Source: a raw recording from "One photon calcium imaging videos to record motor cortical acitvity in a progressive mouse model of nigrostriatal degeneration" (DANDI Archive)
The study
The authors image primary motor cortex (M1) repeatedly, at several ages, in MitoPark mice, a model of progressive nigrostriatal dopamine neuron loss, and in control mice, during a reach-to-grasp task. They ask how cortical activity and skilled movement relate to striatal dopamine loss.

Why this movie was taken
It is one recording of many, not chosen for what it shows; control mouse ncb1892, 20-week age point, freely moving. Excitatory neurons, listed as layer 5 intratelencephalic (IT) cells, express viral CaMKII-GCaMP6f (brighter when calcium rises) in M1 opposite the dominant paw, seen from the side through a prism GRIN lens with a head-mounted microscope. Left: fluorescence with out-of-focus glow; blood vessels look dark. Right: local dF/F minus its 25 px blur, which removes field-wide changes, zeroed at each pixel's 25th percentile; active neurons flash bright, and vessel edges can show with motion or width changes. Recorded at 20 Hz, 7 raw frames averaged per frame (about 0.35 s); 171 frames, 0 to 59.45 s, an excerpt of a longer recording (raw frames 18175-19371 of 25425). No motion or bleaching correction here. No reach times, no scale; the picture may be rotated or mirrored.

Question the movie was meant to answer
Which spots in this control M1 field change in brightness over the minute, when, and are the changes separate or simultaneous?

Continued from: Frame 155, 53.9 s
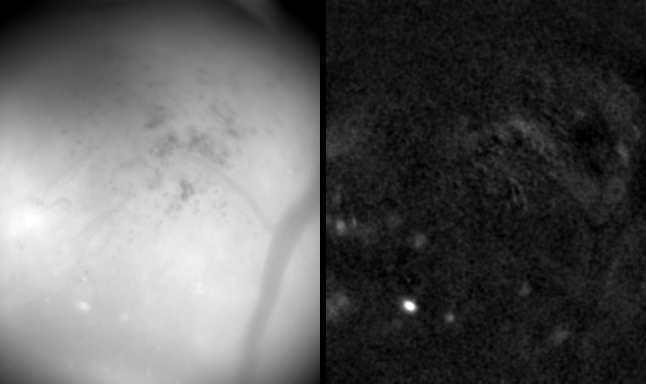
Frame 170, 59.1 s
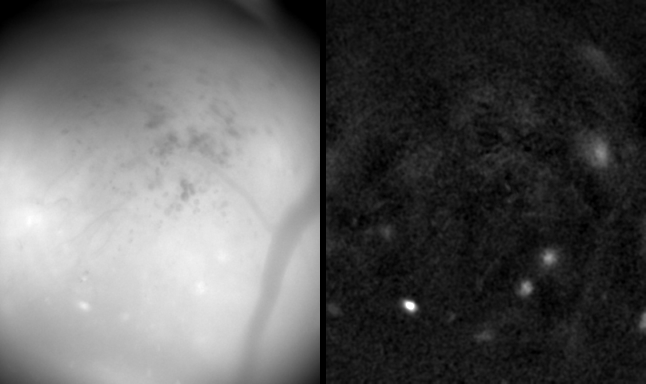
The lower cell completes its long bout while activity elsewhere moves from the bright margin toward the large vessel. It keeps climbing to about 56.3 s, roughly four seconds after it first appeared, which probably requires repeated spiking. It still looks intense at 59.1 s, but has by then lost about half of its peak signal, at much the same rate as after its first bout, as expected once spiking slows or stops. The margin cells and rounded cell fade. At the field edge, the neuron level with the lower cell, active from 2.4 s and quiet since, brightens again with a softer spot beside it and peaks near 55.3 s.

The neuron nearer the large vessel, almost quiet at 55.6 s, is bright by 56.7 s and peaks near 57.7 s, probably in a renewed bout. A brief spot closer to the vessel peaks at 56.0 s and fades. Between the two, a third centre rises from 56.3 s, is compact by 57.4 s and is brightest at 59.1 s, when the first has dimmed. The two lasting cells have raw-fluorescence counterparts, so they overlap with separate time courses.

Beyond the vessel junction, a broad glow appears from 58.4 s, probably defocused cells. The earlier bright and dark areas there vanished by 55.6 s as motion eased, favouring displacement or focus change.

Across the minute, most changes were separate or staggered, with brief local groups and no sign of a burst across the field.

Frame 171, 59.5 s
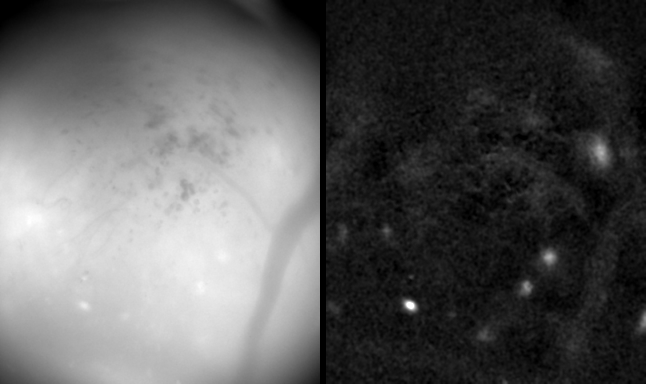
The same neurons stay active as the excerpt ends, and no new burst is clear in this last 0.35 s step. The lower cell still looks intense, but its signal has fallen to a little under half of its peak near 56.3 s and keeps falling, so its spiking has probably slowed or stopped and calcium is being cleared. Near the large vessel, the later-recruited neighbour brightens slightly while the first neuron dims slightly, continuing trends already under way rather than starting new events.

The broad glow beyond the vessel junction brightens and shows a more defined core, which strengthens the case for defocused active cells. However, the large vessel, the fine branch and the speckles stand out together again, so slight displacement or a focus change may contribute to its shape. The same caution applies to the faint spots at the bright margin and on the curled structure, seen too briefly to call firing.

Several signals are therefore cut off before they return to baseline, and their durations remain unknown.

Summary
Primary motor cortex neurons, listed as layer 5 IT cells, signal through spikes that admit calcium and brighten GCaMP6f. Such cells connect motor cortex to the striatum of both sides (PMC10601372). Here a small, changing set of cells was active, and many of them fired more than once. Three compact cells were bright at 0 s. The lower cell peaked near 3.8 s and again near 10 s, stayed near baseline from about 18 to 52 s, then climbed for four seconds to a third peak at 56.3 s. Its neighbour fired from 8.8 s and is the same spot as the early leader of the marginal group, which fired again near 24 s, 30 s and 34 s. The middle cell of the cluster beside the vessel fired near 4 s, 9 to 14 s and 27 s. Local groups formed near the bright margin at 23.8 to 24.5 s, 37.4 to 38.1 s, 42.7 s and 46.9 to 48.6 s. The brightest signal, at 24.5 s, was two touching neurons. Brain displacement recurred, most abruptly at 25.2 s, but was always less than a tenth of a soma's width from one frame to the next.

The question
The movie answers partly. Compact cells clearly change separately: at 0 s the lower cell, a marginal cell and a cell nearer the vessel are active; at 11.5 s the lower cell, its neighbour and a vessel cluster; at 25.2 s marginal cells; at 43.7 s the soma below the early leader and the rounded cell; at 59.5 s the lower cell and two near the vessel. Onsets within local groups overlap but are usually staggered. Of 64 spots, at most 7 were rising together, which time-shuffled traces match by chance (up to 8). Neighbours start together slightly more often than distant cells, an excess too weak to separate from scattered light. The soft rises at 14.7 to 15.7 s were no more simultaneous than other moments. The unsubtracted field varied by only 1 to 3% with no sharp burst, and bright cells exceed the display range, so their peaks and decays are hidden. Soft glows, vessel-edge signals and frames with displacement remain ambiguous.

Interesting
1. The same positions light up repeatedly: the lower cell, its neighbour, the middle vessel cell, the edge cell (2.4 to 12 s and about 55 s), the outer marginal neuron (17.5, 24 and 42.7 s) and the rounded cell (11 to 20 s and 43 to 53 s). Particular cells may be reused in repeated behaviour. Confidence is high that the positions match, moderate that each is one cell, low on the link to behaviour. Motion-corrected extraction over the full recording, aligned to video, would test this.

2. Bright signals decay over seconds, with time constants mostly of 2 to 5 s, and the lower cell falls at a similar rate after its first and last bouts. Five spikes give a GCaMP6f half-decay of about 0.3 s in hippocampal dendrites (PMC5138832). Tapering spikes or slow clearance in heavily loaded, strongly expressing cells could explain the difference. The same mouse at 14 weeks decays as slowly and another control faster, so this may vary between preparations. I am confident of the decays, moderately confident that multi-second climbs mean repeated spiking. Simultaneous electrophysiology would separate these.

3. Marginal neurons surged at 24.1 to 24.5 s, before the abrupt displacement at 25.2 s. Their firing could precede a body movement, but over the whole minute the number of rising cells did not track displacement, so chance is the simpler reading. Confidence is very low. Aligning unaveraged traces to an accelerometer and reach times, against time-shuffled controls, would test it.

